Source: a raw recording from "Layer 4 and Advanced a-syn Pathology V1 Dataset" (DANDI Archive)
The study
Alpha-synuclein preformed fibrils, which seed Lewy-like aggregates, were injected into mouse primary visual cortex (V1), and neuronal calcium was imaged there in living mice months later. The collection covers Scnn1a-Cre:GCaMP8s mice at 3-6 months and Thy1-jRGECO1a mice at a later stage.

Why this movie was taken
It is one of many runs made to follow V1 activity after injection. This is a spontaneous activity run (no visual stimulus times given) in live Scnn1a-Cre:GCaMP8s mouse 1778, 5 months after injection; the file does not say whether it received fibrils or was a control. GCaMP8s, mainly in layer 4 excitatory neurons, brightens when they fire; it does not label aggregates. Left: fluorescence, fixed contrast. Right: same field, rise above each pixel's 30th percentile in this clip, black 0% to white +70%; fine speckle is noise, embossed edges are tissue motion. The clip is a 59.6 s excerpt (raw frames 1852-2451 of 3000, recorded at 10 Hz), four raw frames averaged per frame, about 0.4 s apart, so brief events are blurred. Frames were rigidly aligned (largest shift 1 px) and smoothed; bleaching was not corrected. Scale and depth are not recorded; the picture may be rotated or mirrored.

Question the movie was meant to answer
Which cells, if any, change in calcium signal without a stated stimulus, when, where, and do any change together?

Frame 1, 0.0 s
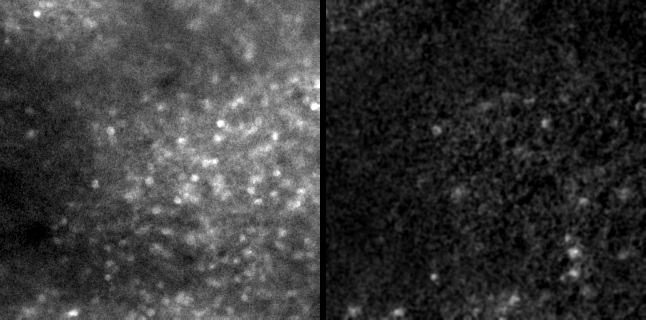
These are mainly layer 4 excitatory neurons of V1, the cells that receive much of the visual input from the thalamus and pass it to the upper layers, while also exciting one another. When such a neuron fires, calcium enters through voltage-gated channels and binds GCaMP8s, which brightens and then dims as calcium is pumped out. Without a stated stimulus, firing can still be driven by recurrent circuits, thalamic input and arousal. The run asks which cells fire this way and whether any fire together; it cannot by itself show a fibril effect, since this mouse's treatment is not given and aggregates are unlabelled.

At this moment the network is mostly quiet, with sparse activity. Many compact bodies, probably somata, stand out in a densely labelled zone, yet most sit near their own baseline, so their resting brightness probably reflects indicator level and focus more than firing. A small minority are raised: a close group below the dense zone, several near the bottom margin, and isolated cells elsewhere, including the single spot in the close-up. Their calcium is elevated together, but one frame cannot show whether they began firing together. The poorly labelled flank is probably vessel shadow or weak expression, so its silence says little.

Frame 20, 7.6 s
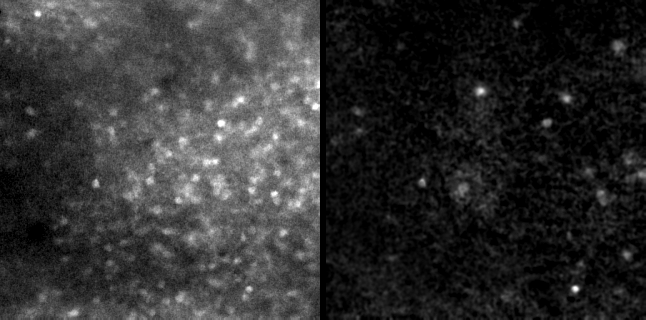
The network shifts from one sparse set of active neurons, through a lull, to a largely different set. Cells at the bottom margin peak near 0.8 s and fade, while the group below the dense zone holds on, one member peaking near 2.0 s and still raised at 3.6 s. Such persistence suggests repeated firing, since GCaMP8s usually decays within a second after brief spiking. Two cells near the field edge brighten briefly at 2.0 to 2.4 s and a low dense-zone cell at 4.4 s, but by 5.2 s almost no cell is above baseline. By 7.2 to 7.6 s about a dozen scattered somata have brightened, one of them in the poorly labelled flank, most of them weak or undetectable at 6.4 s. This supports loosely coincident recruitment, probably through shared thalamic, recurrent or arousal-related input. One cell within the dense zone, raised at 0 s, is active again after its quiet period.

The whole field also brightens diffusely four times, by about 15 to 20% at 2.0 to 2.4, 4.4, 6.0 and 7.2 s, falling back each time within about a second. The scattered recruitment accompanies the fourth rise and outlasts it. Synchronous axons and dendrites could produce these swings, but focus shift or altered light could too, so I would not call them population bursts.

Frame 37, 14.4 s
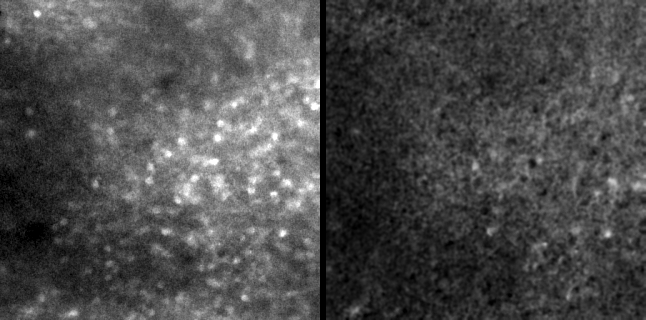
The scattered recruitment at 7.6 s breaks up cell by cell, and the network returns to a lull through weaker shared swings. At 8.8 s two upper cells in the dense zone stay raised while a third has weakened; by 10.0 s nearly all have dimmed, which fits firing of different durations rather than one shared shutdown. A lower cell there is weak at 8.8 s, brightens from 9.2 s and peaks at 10.0 s, probably after renewed spiking, and a soma below the zone is up at 8.8 to 9.6 s. A small patch at the edge of the dense zone is brightest at 11.2 s, then fades, and by 13.2 s almost every cell lies at or below baseline. Broad rises of about 12 to 14% peak near 8.8 to 9.2, 10.4 and 11.2 s.

By 14.4 s the labelled tissue brightens diffusely, with only a few somata standing out, including some near that edge patch. The poorly labelled flank shares the rise, about 17% against 22% in the dense zone; the rise map merely mutes dim tissue. Evenly added stray light would lift the dim flank proportionally most, so it is unlikely. Cell bodies gain less contrast than their surroundings gain signal, which favours neuropil input over a simple change in illumination, although paired edges show a slight tissue shift as well.

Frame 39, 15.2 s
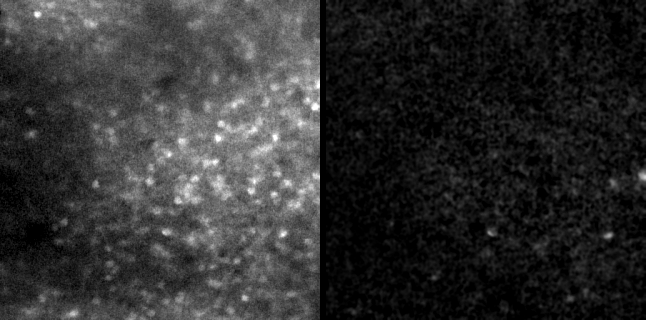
The diffuse calcium signal falls most of the way to baseline within one frame, leaving a sparse handful of neurons active. At 14.8 s the labelled tissue is still broadly raised, by nearly 20% in the dense zone and by about 14% in the dark flank, but by 15.2 s only about 5% remains. Because the paired edges fade at 14.8 s while the diffuse signal remains, sideways tissue shift alone is unlikely to explain it. A brief neuropil volley ending together, a change in focus, or both during a movement or arousal episode could.

Individual cells follow their own courses. A neuron at the margin of the dense zone brightens through 14.8 s to become the strongest signal at 15.2 s, probably from continued spiking, though the field edge cuts it off. Its neighbour persists but weakens, and a small patch between them fades. Below the dense zone, two separated somata remain raised. Their overlap is loose co-activity, not proof of shared input.

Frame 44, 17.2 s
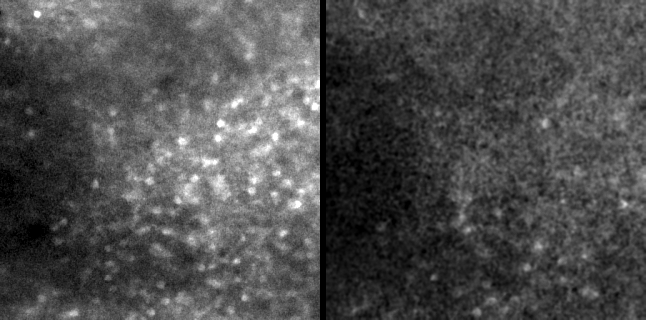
The shared signal swings through a deep trough and back up, while a different set of neurons becomes active. The diffuse calcium signal keeps falling until 16.0 s, when nearly all tissue is below baseline, then climbs to a broad rise at 17.2 s. The two somata below the dense zone stay raised at 15.6 s against this fall, then fade by 16.4 s, as does the neuron at the field margin. Their slower decline fits firing of their own, outlasting the shared signal.

As the field recovers, a soma in the upper dense zone appears weakly at 16.8 s and stands out at 17.2 s, along with the patch at the zone's edge and scattered cells below. That upper soma is one already active at 0 s and near 7.6 s. The dark flank takes part too, though less than the dense zone. Together these probably reflect renewed shared synaptic drive, perhaps a change in cortical state; in other recordings from mouse V1, neuropil fluctuations are coherent over at least 200 micrometres, more so than the firing of cells (PMC5519560). A focus shift could still add to the diffuse part, and the spacing of the rises so far is too uneven to call a rhythm.

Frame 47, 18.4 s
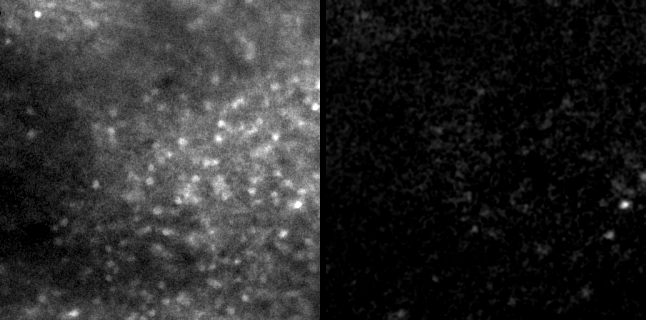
The network drops out of another broadly raised state, while one neuron fires strongly through the transition. This soma, low in the dense zone near the field edge and briefly active once before at 4.4 s, is only weakly raised at 17.2 s, strong by 17.6 s, and still clearly active at 18.4 s. Its calcium probably reflects a burst or repeated spikes, with the later part including indicator decay. A second soma just below it, one of the two that outlasted the fall at 15.6 s, stands out again at 18.0 s, then weakens. Their overlap is staggered, which argues against a single simultaneous trigger but allows shared drive or one local circuit.

The upper soma seen at 17.2 s is already lost at 17.6 s, while the diffuse signal is at its peak, so it follows its own brief course. That diffuse signal weakens at 18.0 s and reaches near baseline by 18.4 s. Synchronous neuropil input ending could explain this, but small dark patches within the dense zone at 18.0 s show some tissue shift too.

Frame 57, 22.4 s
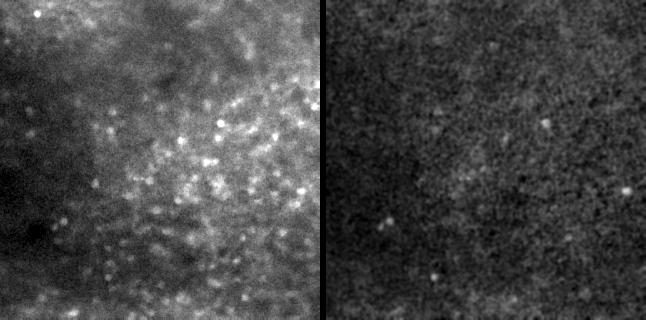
The network passes through two more broadly raised states, separated by a deep trough, and each finds a partly different set of neurons active. The strong soma low in the dense zone is nearly gone by 19.2 s, while the cell cut by the field edge, already active at 15.2 s, peaks again at 19.2 s and fades slowly through 20.4 s, probably from repeated spiking. A soma beside the dark flank brightens at 20.4 s, is almost lost in the trough, then returns at 22.4 s with its immediate neighbour. Also raised at 22.4 s are the soma in the upper dense zone last seen at 17.2 s, one near the field edge just above the earlier strong cell, and another in the lower field. This is loose co-activity in which several cells recur but the combination changes.

The broad rises so far come 1.6 to 4 s apart, too irregular for a rhythm. Slow changes in cortical state could drive them. Embossed edges at 20.4 s show tissue motion, but that frame is not the brightest, and the trough at 21.2 s dims nearly everything, flank included, so sideways motion alone does not explain the swings.

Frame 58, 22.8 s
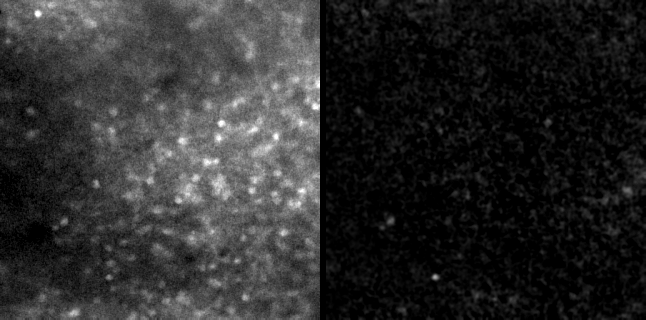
The latest broad rise ends within one frame, and most neurons active with it dim too, but not equally. The upper dense-zone soma and the one near the field edge fall to faint remnants by 22.8 s, losing more signal than the tissue around them. That extra loss fits firing that has stopped or slowed, with calcium being cleared and GCaMP8s releasing it. The soma beside the dark flank also weakens, and its neighbour is nearly lost. The lower-field soma instead keeps most of its rise and becomes the clearest active cell, probably because it is still spiking or fired later. These cells were therefore raised together but did not switch off as a unit.

The diffuse drop, from about 16% to 2%, spans nearly all labelled tissue and the dark flank alike. A shared synaptic volley ending could produce it: in mouse V1 the median half-decay of GCaMP8s after a visual stimulus is about 0.14 s (PMC10060165). A focus shift could also dim somata and neuropil together, so the cause stays open.

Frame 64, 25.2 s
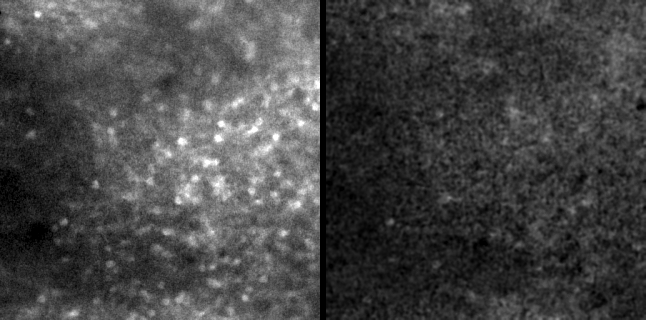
A few neurons fire one after another while the shared signal is low, before a broad rise returns abruptly at 25.2 s. The lower-field soma fades by 23.2 s, so its firing had probably slowed or stopped. A soma below the dense zone is then raised, and stays so through 24.0 s, even as the diffuse signal bottoms out near 23.6 s. Two cells near the field edge are raised together at 23.2 s but fade by 24.0 s, when another dense-zone soma appears briefly. Such staggered activity shows that spiking is not confined to the broadly raised states. The soma beside the dark flank fades, then brightens again at 24.8 s, probably from renewed spiking.

The new rise, about 16%, is as large in the dark flank as in the dense zone, so it is shared by all the tissue in view. Few somata stand out above it, which could mean neuropil input without much local spiking. The tissue has shifted only slightly sideways, too little to brighten the whole field, but a change of focus or light cannot be ruled out.

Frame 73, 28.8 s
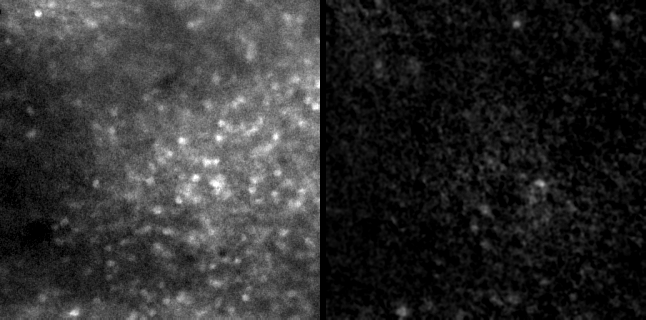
A small cluster of neurons in the dense zone now fires across two shared swings, outlasting both. As the broad rise builds at 25.6 s and peaks at 26.0 s, one soma there brightens strongly. A second, below it, is raised from 25.6 s, stays strong at 26.4 s as the tissue drops from 23% to about 4%, and is still raised at 28.8 s. GCaMP8s should clear faster than that, so this cell probably keeps spiking. Its immediate neighbour brightens at 26.0 s, fades, then brightens again at 27.6 s before fading. A lower-field soma joins by 26.8 s. At 27.6 s roughly a dozen cells across the field are raised together, including one below the dense zone and several in the upper field. Cells within the cluster overlap in a staggered way, suggesting local excitation or shared drive, while the wider recruitment points to common input.

The broad signal returns from 26.8 to 27.6 s and falls by 28.0 s. At 27.2 s the rise is strong around and below the active cluster, and a faint haze lingers there at 28.8 s. That favours some local neuropil activity, or out-of-focus somata, over a purely global change. Dark spots at 25.6 s implicate tissue shift in the preceding swing.

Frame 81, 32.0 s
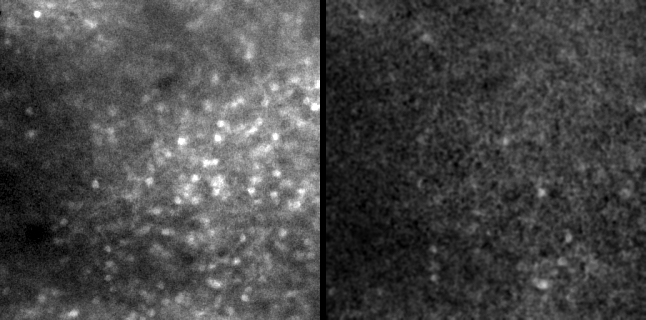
Two touching bodies in the dense zone, probably neighbouring somata, fire in an overlapping sequence while most of the network falls silent. The upper one, already raised at 28.8 s, brightens at 29.2 s as the lower one joins it. By 30.0 s the lower cell leads, and it outlasts its partner, weakening through 30.8 s but still raised at 32.0 s. Probably both spiked repeatedly, with the lower cell continuing longer; mutual excitation or a shared input could explain the overlap, but the order does not show that one drove the other. A soma high in the field and one in the upper dense zone are also raised near 30.4 s.

The diffuse signal is lowest from 30.0 to 30.8 s, so this firing does not need the broad state. That state returns by 31.6 s and by 32.0 s lifts the dark flank almost as much as the dense zone, together with a local patch of activity in the lower field, where a few separate somata stand out. Local recruitment probably rides on the shared rise. Some 4 s have passed since the last clear broad rise, so the timing stays irregular, and a focus shift remains possible.

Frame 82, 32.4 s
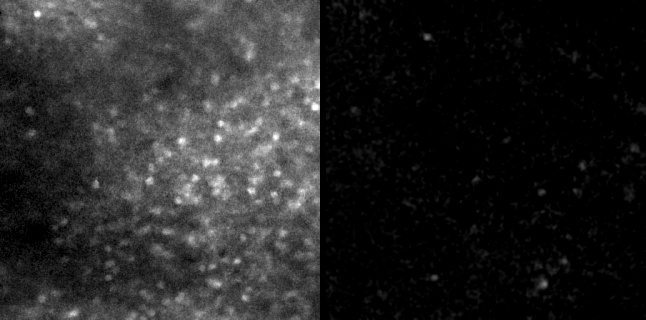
The shared calcium signal collapses within one frame, cutting this broadly raised state short and leaving a scattered minority of neurons active. Nearly all labelled tissue falls from clearly raised at 32.0 s to at or below baseline at 32.4 s. A synchronous volley in axons and dendrites ending could account for this: a loss of about 20 points in 0.4 s is steep but within reach of GCaMP8s, whose median half-decay after visual stimulation in mouse V1 is about 0.14 s (PMC10060165). A focus shift is not needed to explain the speed, though it is not excluded.

Against this fall, the largest lower-field soma and a cell nearer the dark flank stay raised, while their close companions fade or weaken. The soma high in the field that was active near 30.4 s, only faint at 32.0 s, now stands out, so it probably kept spiking or fired again. The dense-zone soma dims but persists. Several weak cells nearby become easier to see mainly because the surrounding signal dropped, so they are not clear new onsets. Local co-activity again ends cell by cell.

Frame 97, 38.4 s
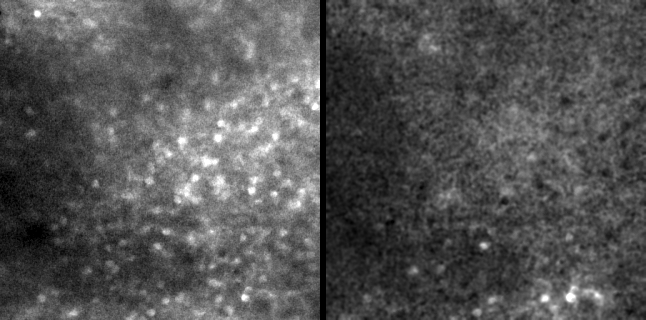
After a quiet trough, two spells of sparse co-activity give way at 38.4 s to a strong, broad calcium rise with a concentrated group of active somata near the lower margin. A lower-field soma stands out alone at 33.6 s, then a weak shared rise appears at 34.4 s. As it passes, at least three somata brighten within one frame at 34.8 s, two below the dense zone and one in the lower field, the clearest joint onset of this stretch. They fade at different rates, and one below the zone is still raised at 36.4 s. A dense-zone cell joins by 35.6 s and peaks at 36.0 s, and the soma high in the field, nearly lost at 34.4 s, climbs to a peak at 36.0 s, probably from renewed spiking. By 37.6 s only traces remain.

The broad rise builds from 38.0 s and at 38.4 s is as strong in the dark flank as in the dense zone, about 23% in each. A uniform change could be shared input to neuropil or an optical change. The lower group is different: its brightest members far exceed the tissue around them, which shows local recruitment. A thin curved line beside the brightest soma has lit up with it and is probably a calcium-filled neurite.

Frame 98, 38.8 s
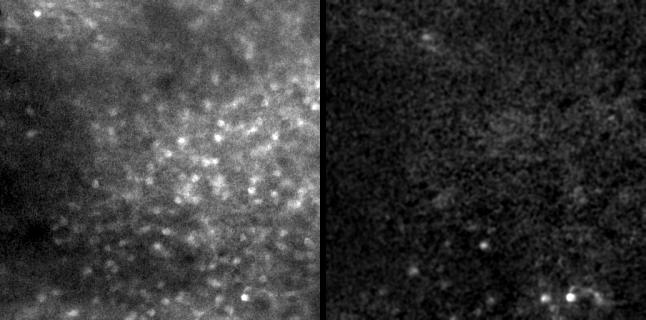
The broadly raised state fades sharply within one frame, while a small group of neurons near the lower margin stays active. The brightest soma there holds its strong signal at 38.8 s as the surrounding tissue drops from about 24% to 9% above baseline, so it is probably still spiking. Its neighbour stays strongly raised, and several fainter companions are nearly lost. The soma below the dense zone and another toward the dark flank also outlast the fall, as does a weak patch high in the field, whereas the faint dense-zone spots fade.

The thin arc beside the brightest soma survives too. A short stem leaves that soma and curves toward the arc, with only a faint gap between them, so the arc is probably a neurite filled with calcium, perhaps the cell's own dendrite, though a join is not fully resolved. The lower group's co-activity thus looks like real local firing, while a focus shift may still contribute to the abrupt diffuse drop.

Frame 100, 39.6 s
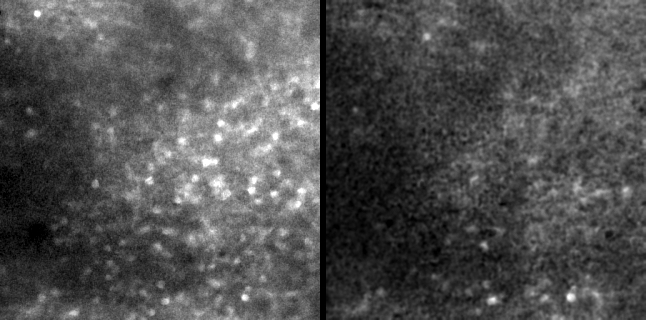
The densely labelled tissue climbs back into a broadly raised state while activity along the lower margin passes partly to another neuron. The rise begins at 39.2 s on the dense side and strengthens by 39.6 s, reaching about 23% there and 16% in the dark flank. It comes only about 1.2 s after the last one, so the timing remains irregular. This stepwise, uneven build-up fits recruited synaptic input to neuropil, but dark spots near the field edge keep a small tissue or focus shift possible.

The brightest lower-margin soma weakens yet stays raised, and its neighbour fades. Another soma, nearer the dark flank and only faint at 38.8 s, brightens at 39.2 s and persists, so it probably started firing before the shared rise was full. The soma below the dense zone dims, while a cell near the field edge and a patch beside it emerge at 39.6 s. The thin arc has faded alongside the bright soma since 38.8 s, consistent with, but not proof of, its being that cell's dendrite.

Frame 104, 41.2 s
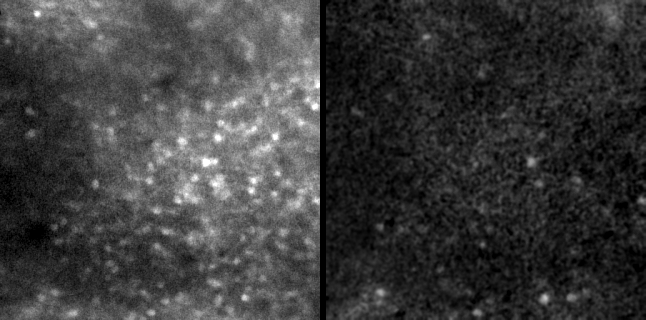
The network eases out of its broadly raised state into sparse firing, and this time the shared signal ebbs slowly, from about 22% at 39.6 s to 16% at 40.4 s and 11% at 41.2 s, still about half of its peak. Waning synaptic input to neuropil explains such a slow decline more easily than a single focus jump does, though a persistent dark spot near the field edge at 40.4 to 40.8 s still shows some shift.

Against this decline, a dense-zone soma, faint at 39.6 s, brightens to a peak at 40.4 to 40.8 s and then dims, probably after repeated spikes. A few weaker cells below it overlap without matching its course.

Along the lower margin, the former brightest soma weakens while its neighbour takes the lead by 41.2 s, and another cell emerges toward the dark flank. The arc brightens again at 40.0 s as the bright soma dims, so I now doubt it is that cell's dendrite; another neuron's process or local neuropil is at least as likely.

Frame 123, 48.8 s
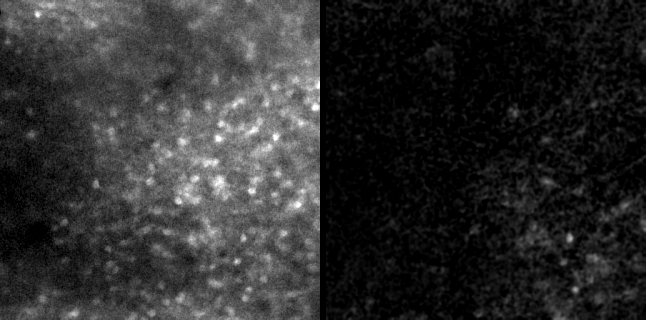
A local part of the network is recruited twice out of a deep trough, on top of one broad swing. At 42.4 s, with tissue near baseline, a dense-zone soma, one at the field edge and one at the lower margin are clearly raised; the first two dim by 43.6 s and the third is nearly lost, fitting loosely overlapping firing. A small dense-zone patch appears at 43.6 s and is strongest at 44.4 s, when the whole field, dark flank included, rises by about 15%, and it outlasts that swing at 44.8 s.

By 46.4 s the calcium rise centres on tissue near that patch and just below it, 20 to 29% there against 10% or less over most of the field, with haze around two foci and two sharp somata nearby. So localized a rise favours a local neuropil volley with out-of-focus somata, probably from recurrent excitation or shared input, over a uniform focus shift. It has mostly gone by 47.6 s, though the low dense-zone cell that fired at 17.6 to 18.4 s outlasts it.

At 48.8 s a weaker rise returns on the same side, lower down. Of the two sharp somata, the one lost at 47.6 s brightens again, while the other merely lingers from its earlier firing, so repeated co-recruitment is not shown. Fine streaks point to some tissue shift.

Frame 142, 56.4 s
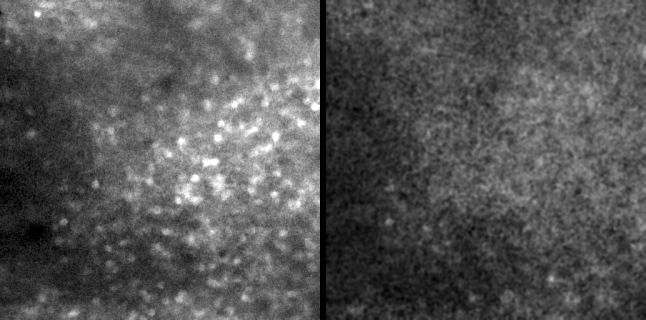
The shared calcium signal swings up and down several more times, ending at 56.4 s in the largest rise so far, while a changing minority of neurons fires. The sharp soma below the dense zone stays raised at 50.0 s, probably from continued spiking, and is joined by the one near the field edge; only traces survive the deep trough at 51.2 s. The other sharp soma in the lower field then fires anew at 51.6 to 52.0 s. The weaker rise at 52.8 s favours the upper and middle tissue rather than the patch recruited earlier, so its spatial balance varies from swing to swing.

A separate lower-margin soma brightens strongly at 54.4 s and peaks at 54.8 s. In the dense zone, two touching bodies, faint as one spot in the trough at 54.0 s, brighten together from 54.8 s to a peak at 55.2 s; one of them is the soma that peaked at 40.4 to 40.8 s, when its partner was quiet. The pair's rise has almost sunk to the level of the surrounding tissue by 56.4 s, fitting a brief burst.

Now nearly all tissue rises, about 28% in the dense zone and 24% in the dark flank, with few distinct somata. Sideways shift is negligible. Cell bodies gain less contrast than their surroundings gain signal, so shared neuropil input probably contributes, though focus shift remains possible.

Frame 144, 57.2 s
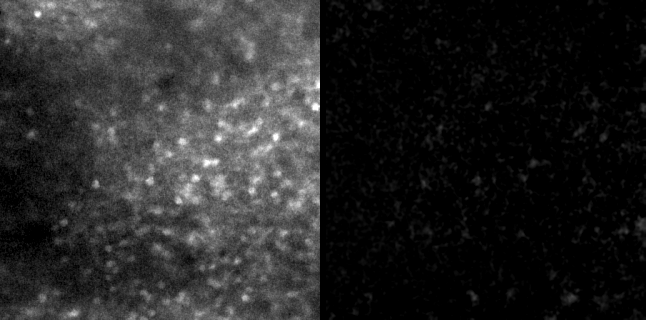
The network falls from its broad calcium rise into a deep trough in two steps, while neurons along the lower margin follow their own course. By 56.8 s about half the shared signal has gone from the dense zone, which no longer stands out from its surroundings, but the dark flank has lost little; by 57.2 s most tissue lies at or below baseline. A fall that begins in one part of the tissue is easier to explain by waning input to neuropil and GCaMP8s decay than by a uniform change of light, though a focus shift cannot be excluded.

As the shared signal recedes, a lower-margin soma brightens and a hazy patch emerges beside the small soma raised at 56.4 s. These rises against the general fall favour brief local firing, probably with out-of-focus cells or neurites in the patch. Both are faint by 57.2 s. Two somata beside the dark flank fade earlier. The touching dense-zone pair leaves only a trace, giving no sign of a renewed burst.

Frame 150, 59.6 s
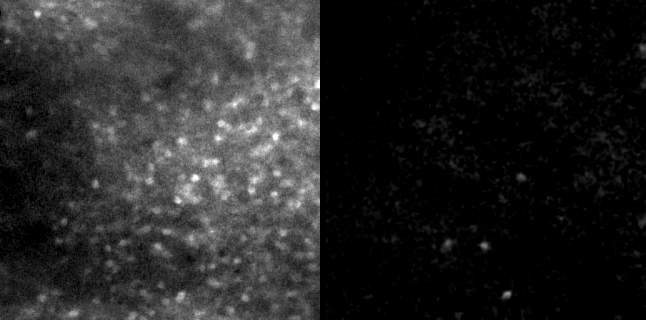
The clip closes with a few neurons firing in sequence after one more brief broad rise. Nearly all tissue is below baseline at 58.0 s, climbs by about 16 points at 58.4 s and is mostly back by 58.8 s. The dark flank takes part almost as much as the dense zone, as it has in most of the broad rises, and the lower field brightens most, so nothing marks this swing as different in kind. It is only brief and starts from a low level. The tissue barely shifts, so shared neuropil input remains as plausible here as before, with a change of light or focus still possible.

A soma below the dense zone behaves differently: already raised at 58.4 s, it peaks at 58.8 s as the field darkens and remains active at 59.6 s, probably through repeated spikes. Its companion just above fades, while a neighbour toward the dark flank, one of the cells that fired together at 34.8 s, strengthens. A lower-margin soma, faint at 59.2 s, and a dense-zone soma then brighten by 59.6 s. As through much of the clip, this is sparse, staggered co-activity, compatible with shared drive but not proof of connection.

